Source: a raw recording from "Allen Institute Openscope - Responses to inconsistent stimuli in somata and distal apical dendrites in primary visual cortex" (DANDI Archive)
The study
Head-fixed mice on a running disc were habituated over days to visual sequences with consistent features (Gabor-patch images, or squares flowing in one direction). Inconsistent events were then introduced during two-photon calcium imaging of pyramidal neurons in primary visual cortex, in one of four planes: cell bodies or distal apical dendrites of layer 2/3 or layer 5.

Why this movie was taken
It is one excerpt of many recordings collected to compare cell bodies and dendrites across sessions; it was not chosen for its content. Awake female mouse 433414 (Cux2-CreERT2;Camk2a-tTA;Ai93, 106 days old), session 1 of 3; layer 2/3 distal apical dendrites, 60 µm deep (a few cell bodies may be present). GCaMP6f brightens when calcium rises. Left: fluorescence, fixed contrast. Right: dF/F against each pixel's median in this clip, black 0% to white +58%, dim pixels damped. Clip 0 to 47.47 s, 160 frames, each averaging 9 raw frames (about 0.3 s), so fast events are blurred; smoothed, motion-corrected by the authors; 1.04 µm pixels. Squares flow leftward (temporal to nasal) at 50 degrees/s throughout; 25% reverse from 19.4 to 23.4 s. The mouse is almost stationary; pupil diameter ranges from 0.40 to 0.66 mm, largest at about 10 to 12 s.

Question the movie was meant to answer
Does dendritic calcium activity change during inconsistent flow compared with consistent flow, and if so where and when?

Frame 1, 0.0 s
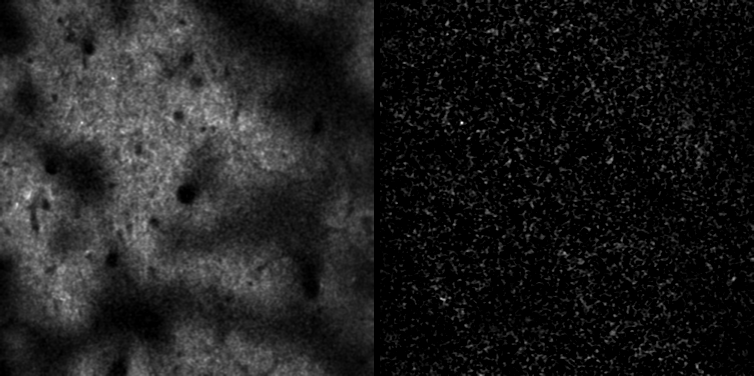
The distal apical tufts of layer 2/3 pyramidal neurons fill this plane 60 µm below the pia, so densely interwoven that GCaMP6f lights them as a granular neuropil rather than as separable cells. Blood vessels carry no indicator: the small, sharp dark holes are probably vessels crossing the plane, and the broad dark bands are probably shadows of pial vessels above. In cortex generally, tufts at this depth receive long-range feedback and neuromodulatory input, while feedforward visual drive arrives mainly on basal and proximal dendrites. Calcium can enter a tuft through NMDA receptors, local dendritic spikes or somatic action potentials that back-propagate, and GCaMP6f alone does not tell these apart. The experiment asks whether tufts, having experienced consistent flow for days, respond differently when a quarter of the squares reverse, as expected if feedback carries predictions.

For now the squares flow consistently and the tufts are mostly quiet. The dF/F shows fine, weak speckle across the neuropil, largely photon noise, with no branch-length or field-wide rise; one or two brighter micron-scale spots could be spines or short dendritic segments, but a single frame cannot establish that. The resting fluorescence therefore reflects baseline calcium and indicator density, not strong ongoing activity.

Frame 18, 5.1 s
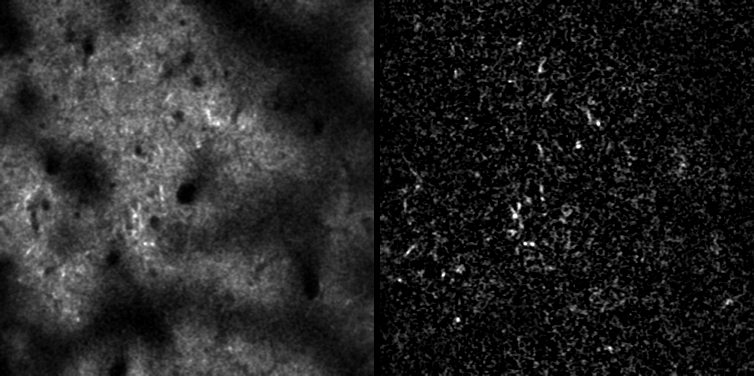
Several tuft segments have just taken up calcium together, within one frame (about 0.3 s). At 4.8 s only a few pieces at the left were lit. By 5.1 s, short thread-like stretches and micron-scale spots scattered across the neuropil have brightened in both fluorescence and dF/F, most densely to the lower left of the central vessel. Smaller bouts came first: a few spots and pieces at 2.1 to 2.4 s, branch-length pieces in the centre and upper field at 3.9 s, and one segment near the upper-left edge at 4.5 s.

The elongated shapes fit dendritic branches running briefly through the plane; the compact spots could be spines or branches crossing it steeply. Most of the neuropil stays quiet, so a few cells are active rather than the whole population. Shared timing in separate segments suggests back-propagating spikes filling one or a few tufts, or input common to several neurons; these branches cannot be traced to their somata. Vessel outlines barely change, which argues against a large focal shift.

The flow is still consistent, so this activity sets the baseline against which any response to the reversal must be judged.

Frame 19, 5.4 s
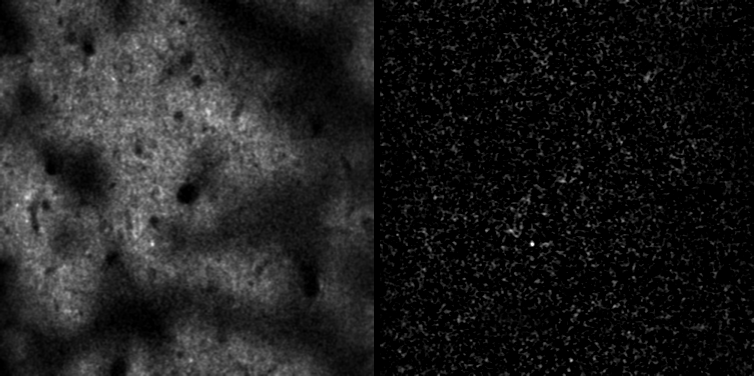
The tuft segments that lit together at 5.1 s have almost all returned to baseline within one frame, about 0.3 s. Separate stretches across the neuropil fade at once, with no spread along a branch. One micron-scale spot, the neighbour of another that went dark, stays bright, and a faint curved trace remains where the active cluster was densest.

Calcium entry has probably stopped, and pumps and diffusion have cleared it quickly, as thin dendrites and spines can. GCaMP6f can decay over a few hundred milliseconds after a brief event, so one or a few spikes would fit better than a sustained plateau. The surviving spot could be a spine or steeply crossing branch with slower clearance or further input.

A small axial movement that carried bright branches out of the plane would also look abrupt, but the resting texture of the neuropil and the vessel outlines match between the two frames, so clearance is the simpler reading. The flow has not changed, so no stimulus switch explains the fall.

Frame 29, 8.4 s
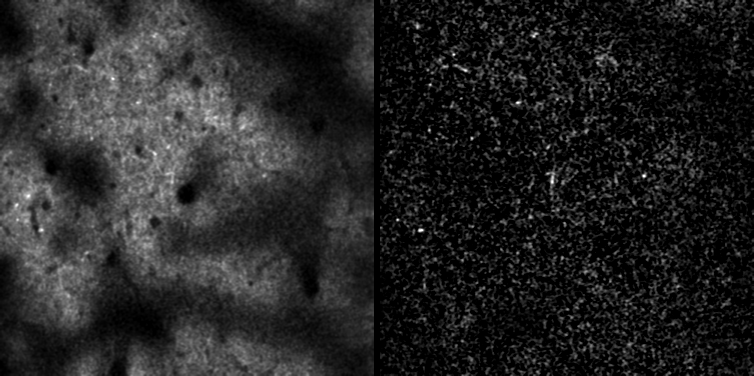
Tuft calcium now rises on two scales after about 2.5 seconds of near quiet. The spot that outlasted the 5.1 s event was gone by 6.0 s, and apart from a pair of spots near that site at 6.6 s the tufts stayed near baseline until 7.8 s. At 8.1 s branch-like pieces and spots light in the centre and upper field, and the whole neuropil steps up within the same frame. By 8.4 s those sharp pieces have mostly been replaced by others, while the broad rise grows further, to about twice its level at 7.8 s.

The broad rise is probably many tufts each gaining a little calcium, plus out-of-focus light. It begins while the pupil is dilating from its low at 4 to 6 s towards its largest size at 10 to 12 s. In other work on still mice, noradrenergic and cholinergic axons in cortex become active about 1 and 0.5 s before dilation (PMC5105162), so rising arousal is a plausible but untested cause. The neuropil's resting texture is unchanged, so a focal shift does not readily explain a rise across the whole field. The flow remains consistent, so tuft activity can change without any reversal.

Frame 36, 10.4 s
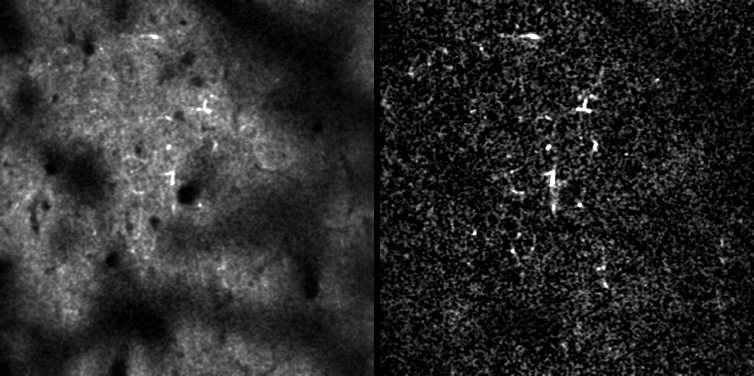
The neuropil reaches its highest calcium of the clip so far, and on top of it a set of tuft branches lights strongly together. The hooked branch beside the central vessel, the spot above it and a horizontal piece near the top were weak at 8.4 s, bright at 8.7 s and almost gone by 9.0 s. The hook and spot begin to brighten again at 10.1 s, and at 10.4 s all three are strongly lit, now joined by a forked branch farther right. Recurrence of the same three pieces supports real dendrites firing in brief bouts, perhaps branches of one tuft. The stronger 10.4 s event could be a back-propagated burst or input shared by several cells, and no spread along branches is resolved.

The broad rise that began at 8.1 s has not gone away. It dipped at 9.6 s but stayed above its level before 8 s, then climbed to its maximum now, as the pupil reaches its largest size. That parallel makes an arousal-linked gain in tuft calcium more likely, though one dilation cannot prove it. The flow is still consistent.

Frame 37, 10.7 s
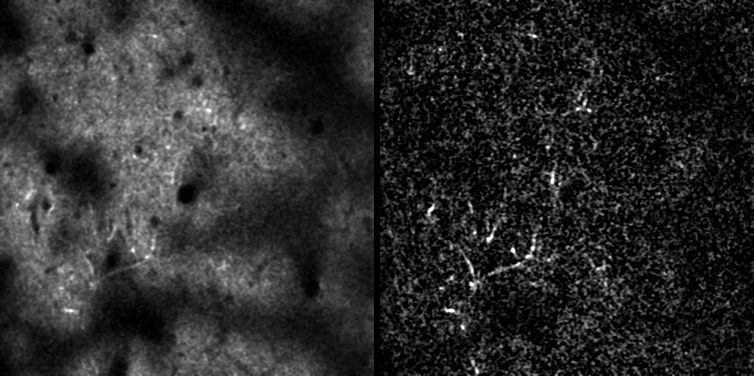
Activity has spread to a different set of tuft branches within one frame, about 0.3 s. The hooked, forked and horizontal branches of 10.4 s fade but keep their shapes and leave residues, as expected for GCaMP6f decaying after a brief event. To the lower left, a long beaded branch now lights for tens of micrometres. A second thin branch runs toward the same point, so the two may belong to one tuft, though the junction is not clearly resolved. The beads could be spines or local swellings.

The beaded branch's upper end and a spot beside it were already weakly lit at 10.4 s. Calcium may therefore have extended along it, or a back-propagating spike may have filled it after the earlier frame.

Because the first group dims in place, the plane was not exchanged wholesale, and the handover probably reflects one group of cells following another. With 0.3 s averaging and one instance, it does not establish a fixed sequence. The neuropil as a whole stays as bright as at 10.4 s, and the flow remains consistent.

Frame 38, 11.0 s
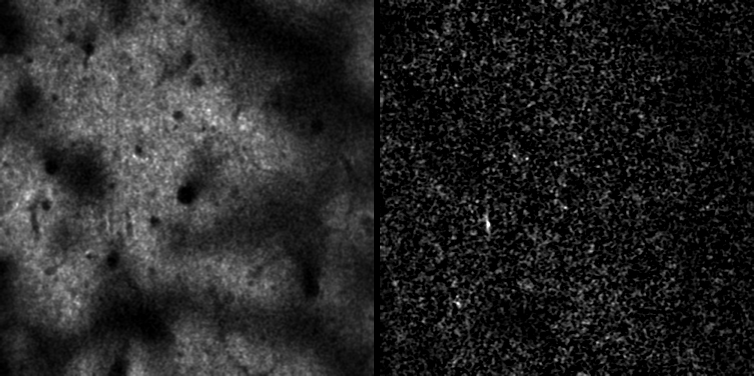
Nearly all the tuft branches lit at 10.7 s have dropped to baseline within one frame, about 0.3 s, including the long beaded branch and the thin one running toward it. The loss is simultaneous across separate branches and leaves almost no residue. Clearance after a brief calcium event could be that fast in thin dendrites. Small vessel outlines vary slightly more than usual at this step, so a small focal contribution cannot be excluded, but the neuropil's texture holds.

One short segment does the opposite: it was faint at 10.7 s, has about doubled, and is now the brightest in the field, while the slanted branch beside it has gone dark. That suggests a different dendrite, or local calcium entry. A tiny spot farther up persists, with a second now beside it, perhaps spines.

The two scales of activity come apart here. The sharp branches have gone, yet the broad neuropil signal, though lower than at 10.7 s, stays about twice its level before 8 s. The dilated pupil thus goes with a diffuse rise across many tufts, while individual branches still fire only in brief bouts. The flow remains consistent.

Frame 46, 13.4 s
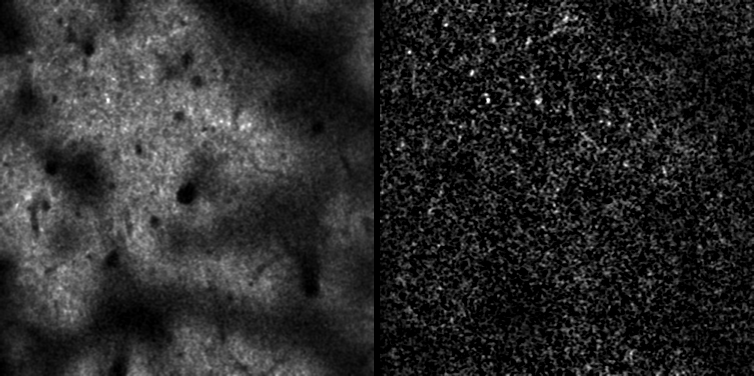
Tuft calcium came in two more bouts after a lull. The short segment bright at 11.0 s was gone by 11.3 s. At 11.6 s a near-vertical branch at lower right lit. By 11.9 s a three-armed piece, at the site of the forked branch of 10.4 s and probably the same dendrite caught at its branch point, had lit strongly with wavy stretches just below it and another at the far left edge. It dimmed in place, still readable at 12.2 s and barely traceable at 12.5 s. Fading with its shape kept is what calcium clearance and GCaMP6f decay predict.

At 12.8 s the hook beside the central vessel, the spot above it and the piece near the top lit together again, a third joint bout, this time without the forked branch. By 13.1 s a straight branch at lower left was active. That branch has now vanished, while micron-scale spots, perhaps spines or steeply crossing branches, stand out in the upper field.

The broad neuropil rise dipped at 12.5 s and has now climbed back almost to its 10.4 s level, with the pupil just past its peak and still wide. The flow is still consistent.

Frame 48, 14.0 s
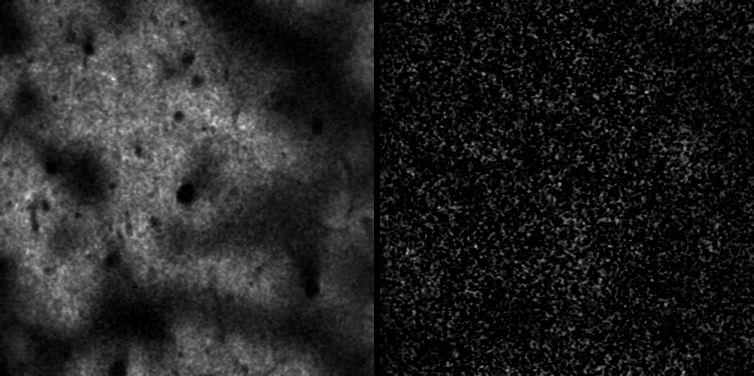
A new set of tuft branches took up calcium at 13.7 s, and all of it is gone by 14.0 s. Branch-length pieces lit together at lower left, near the upper left edge, beside the central vessel and at the bottom. The upper-left-edge segment lies where one lit at 4.5 s, so it is probably a dendrite firing again. Several of the upper micron-scale spots stayed lit in place from 13.4 to 13.7 s, most of them dimmer, so the new branches were added within the same plane, through back-propagating spikes or shared input.

Even the brightest branches leave no clear residue at 14.0 s, unlike the 11.9 s dendrite, which faded over several frames; a briefer calcium event would do that. The neuropil's broad signal has also fallen, to little more than half its 13.4 s level. The pupil is still fairly wide, so if arousal lifts these tufts it does so loosely, with second-scale fluctuations on top.

Flow is still consistent, so this brief bout and quiet belong to the pre-reversal baseline.

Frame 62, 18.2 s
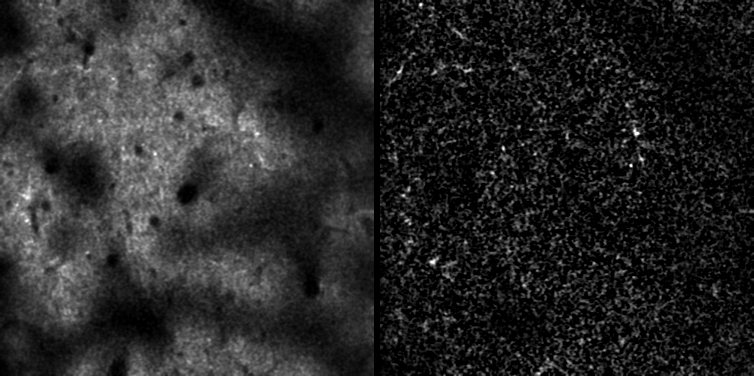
The tufts keep producing sparse, brief calcium events, each in a different small set of branches. After the 14.0 s quiet, small groups of spots and short segments lit near the upper centre at 14.6 s and in the centre and lower left at 16.1 s. At 16.4 s a faint line appeared where the long beaded branch lit at 10.7 s. Under these events the broad neuropil signal climbed from 14.3 s to about 16.1 s and sank again by 17.3 s.

The interval's largest bout followed. A curved branch and two bright spots lit in the upper field at 17.6 s. At 17.9 s the curved branch brightened further, while the two spots gave way to other upper pieces and several at the left edge. By 18.2 s the curved branch has dimmed; thin branches at the upper left and a loose chain of spots near one of the 17.6 s spots now stand out, while a lower-left spot stays lit in place from 17.9 s.

The chain could be one dendrite weaving through the plane, or several spines. Changing membership fits different cells firing sparsely or different local inputs.

The reversal is about 1.2 s away, so this turnover sets the baseline: a few new branches lighting after it would not by itself show a response.

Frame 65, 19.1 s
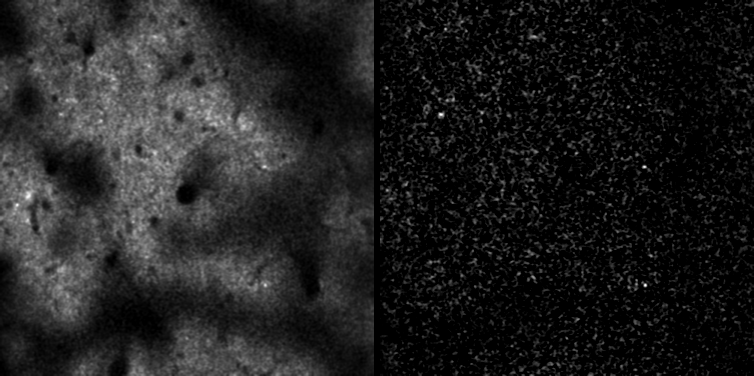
The tufts have fallen into a lull, about 0.3 s before some squares reverse. The thin upper-left branches, the chain of spots and the lower-left spot of 18.2 s were almost all gone by 18.5 s. A few other spots and one short segment lit then, mostly in the central field, and had faded by 18.8 s.

At 19.1 s only three well-separated compact spots stand out, with no branch-length activity. They could be single spines receiving local input or branches crossing the plane steeply; one lies near the lower end of the earlier chain but does not clearly match it. Each is bright in this frame only, so none is yet a secure event.

The neuropil's broad signal has halved since 18.2 s, probably because fewer tufts hold raised calcium, and is back to the low points of 14.3 and 17.3 s, though still above the deepest quiet at 6 s. The pupil has narrowed from its peak. With the tufts starting this low, a return to usual activity after the reversal could be mistaken for a response.

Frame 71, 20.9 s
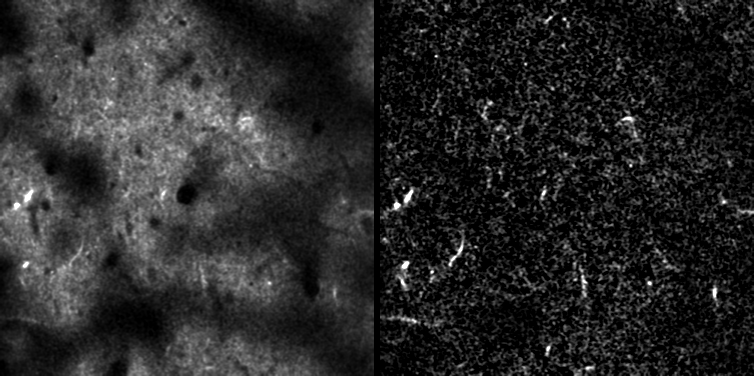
The tufts produced two separate bouts after a quarter of the squares began to reverse at 19.4 s, with little activity between them. At 19.7 s several branches and spots took up calcium, mostly in the upper field, and had gone by 20.0 s. After sparse activity at 20.3 and 20.6 s, many separated branches are bright at 20.9 s, about 1.5 s into the reversal, chiefly at left and below. The brightest, a spot and segment at the left edge, had begun to light at 20.6 s, and a curved piece appears where a slanted one lit at 19.7 s in the upper right. The near-vertical branch at lower right, seen at 11.6 s, lights again. The whole neuropil rises too, to more than twice its level at 19.1 s.

This is one of the largest bouts so far, matched only by that of 10.4 to 10.7 s, and it comes while the averaged pupil is shrinking rather than dilating. Back-propagating spikes in several cells, or shared input to their tufts, could explain it. Feedback signalling the unexpected motion is possible, but an equally large bout occurred under consistent flow, and one trial cannot link this one to the reversal.

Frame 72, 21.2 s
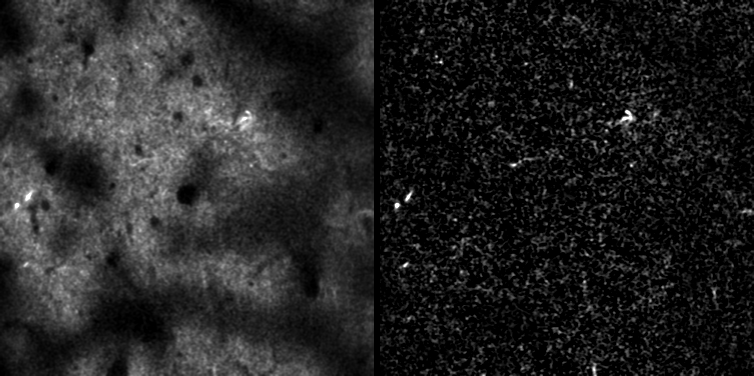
Most tuft branches that took up calcium at 20.9 s have returned near baseline within about 0.3 s, but a few sites outlast the bout. The left-edge spot and short segment stay near their full brightness, the segment slightly narrower, while the compact spot below them has lost over half of its signal, all in exactly the same places. This fits strongly loaded dendrites or spines, some still receiving calcium. The long curved branch leaves at most a weak trace.

The upper-right curved piece does the opposite: it brightens into a compact hook with a slanted segment beside it. Activity near this site at 19.7 s, 20.9 s and now suggests one dendrite firing repeatedly, though its changed shape leaves room for a neighbour. A thin branch above the central vessel is also newly lit.

The neuropil's texture does not shift between the two frames, so the other losses are probably calcium clearance after a brief event. The broad signal falls by about a third at the same time. The reversal is still on, yet the tufts show no sustained, population-wide rise.

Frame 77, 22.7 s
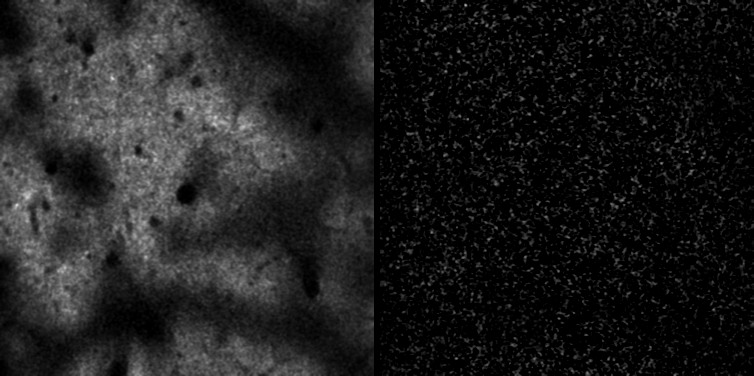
The tufts have gone silent while some squares are still reversed, about 3.3 s into the 4 s reversal. No branch or spot stands out, and the neuropil's broad dF/F has thinned further, making this quieter than 19.1 s just before the reversal.

The activity wound down unevenly. The left-edge spot and segment stayed bright at 21.5 s, and the compact spot below them, which had been fading, brightened again. The segment and lower spot then dropped by 21.8 s, while the left-edge spot lasted longer and left a trace at 22.4 s. Staying bright for 0.6 to 0.9 s before fading is longer than a single brief event would give, so a train of spikes or prolonged local calcium entry is likely in these dendrites or spines. The upper-right hook instead had nearly gone by 21.5 s. A few other sites lit meanwhile: a spot at the upper-left corner at 21.8 s, two spots left of the central vessel at 22.1 s, and a short segment with faint thin branches below them at 22.4 s.

The reversed motion evidently does not hold these tufts active; any response would have to be brief or confined to few cells.

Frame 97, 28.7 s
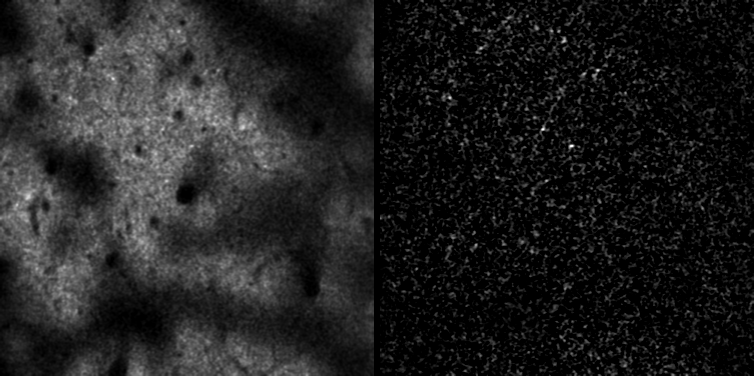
The tufts resume sparse, shifting activity after consistent flow returns at 23.4 s. Scattered weak spots are lit at 23.6 s, and at 23.9 s a cluster of compact spots lights left of the central vessel, about 0.5 s after realignment. By 24.8 s a left-edge spot, the short segment beside it and a compact spot below take up calcium strongly. They match the trio that outlasted the 20.9 s bout, and again the spot stays bright longest, fading over about a second. Recurrence after the squares realigned supports real dendrites or spines, perhaps of one cell, and weakens the idea that the reversal specifically drove them. A response to either change of motion is possible: the trio lit about 1.5 s after reversal and 1.4 s after realignment, but one trial cannot test it.

By 25.7 s the trio has nearly faded and the segment near the upper-left edge, active at 4.5, 13.7 and 18.2 s, is bright again. From 26.6 to 27.2 s many spots and thin branches light over a small broad rise, which has subsided by 27.8 s. At 28.4 s the lower-right vertical branch recurs, and at 28.7 s a faint line of spots, probably one oblique dendrite, crosses the upper field. Overall the neuropil sits lower than before the reversal, as the pupil keeps narrowing.

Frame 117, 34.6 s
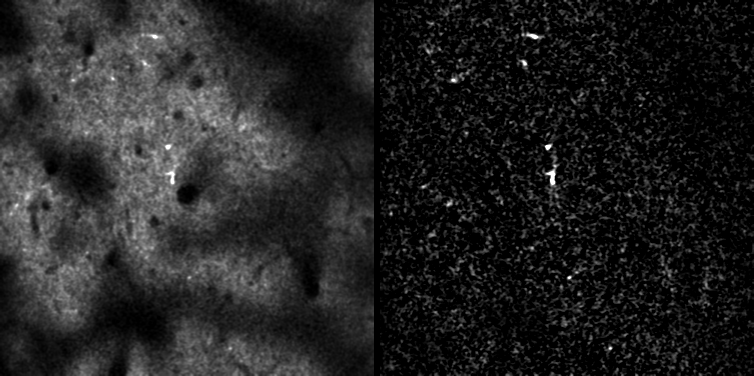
The tufts stayed sparse for several seconds, then one small group took up calcium strongly. At 29.6 s short branches were active right of and below the central vessel, the lower one being the recurrent vertical branch, and at 31.6 to 31.9 s a thin wavy branch lit for tens of micrometres in the upper left, where one lit at 9.9 s. By 32.5 s the field was almost silent, and at 33.7 s only a few spots stood out.

A hooked segment beside the central vessel, a compact spot above it and a short piece near the top began to light at 34.3 s and by 34.6 s are the brightest structures, over a slightly raised neuropil. They are the three that lit together at 8.7, 10.4 and 12.8 s, now after about 21 s of silence. Lighting together each time suggests branches of one cell, or of cells sharing input. In layer 5 of this area, calcium events usually reach the whole tuft and few are confined to one branch (PMC6974354); whether that holds for these layer 2/3 cells is not shown here. A faint thread between hook and spot suggests one branch weaving through the plane.

Consistent flow resumed 11 s ago and the pupil is small, so strong tuft events need neither reversal nor dilation.

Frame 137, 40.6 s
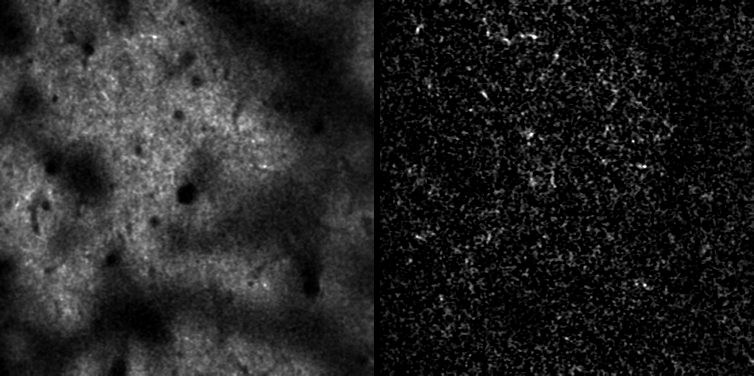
The tufts alternated between near silence and small bouts, some of them repeats. The hooked segment, the spot above it and the top piece had almost gone by 34.9 s. At 35.2 s the lower-right neuropil rose broadly with an oblique branch in it. The trio lit again at 35.8 s, faded in place at 36.1 s, and almost nothing was lit at 36.7 s.

From 37.6 to 38.2 s several compact spots left of the central vessel took up calcium, in the pattern of the 23.9 s cluster; some re-lit at 38.8 s. They are perhaps spines, or one dendrite crossing the plane repeatedly. Other pieces joined at 38.2 and 38.5 s, and at 38.8 s a line of strongly lit spots and a short segment appeared at upper left. Thin oblique branches followed at 39.7 s.

At 40.3 s the hook, spot and top piece lit together once more. By 40.6 s the first two leave a faint trace while a chain of short segments, including the top piece, lights along the top over a weak, broad rise in the upper neuropil. The trio's sixth joint bout shows that some dendrites keep firing as a unit while other participants change. Flow stays consistent, so both silence and recovery occur without a stimulus switch.

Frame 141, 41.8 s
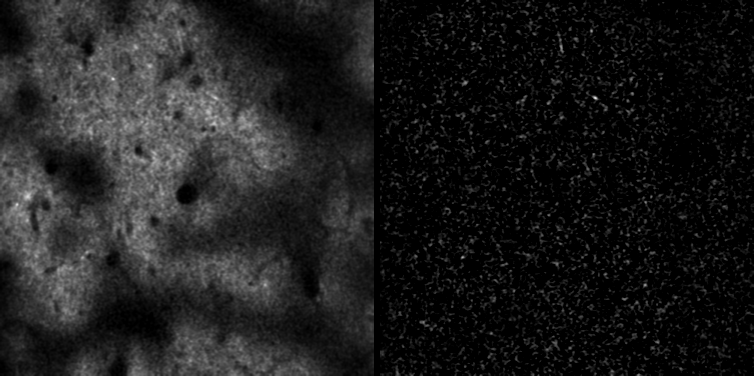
The tufts end this bout within about a second and return to near silence, with flow still consistent. The chain along the top had almost gone by 40.9 s, while the weak rise in the neuropil persisted and became most evident in a patch above and left of the central vessel. A short lower-left segment, already lit at 40.6 s, brightened in place, and the paired spots at right lingered more faintly, as expected for residual calcium and GCaMP6f decay.

At 41.2 s a beaded, nearly vertical branch near the right edge lit for tens of micrometres, visible in raw fluorescence too. It was gone by 41.5 s. Its length favours a back-propagating spike or dendritic spike over input to a single spine.

The broad rise thinned progressively from 40.9 to 41.8 s, to less than half its level, which fits many tufts falling back together. Now only a compact spot and a faint thin branch stand out in the upper field. Vessel outlines and neuropil texture stay the same through this decline, so it probably reflects falling calcium rather than a change of plane.

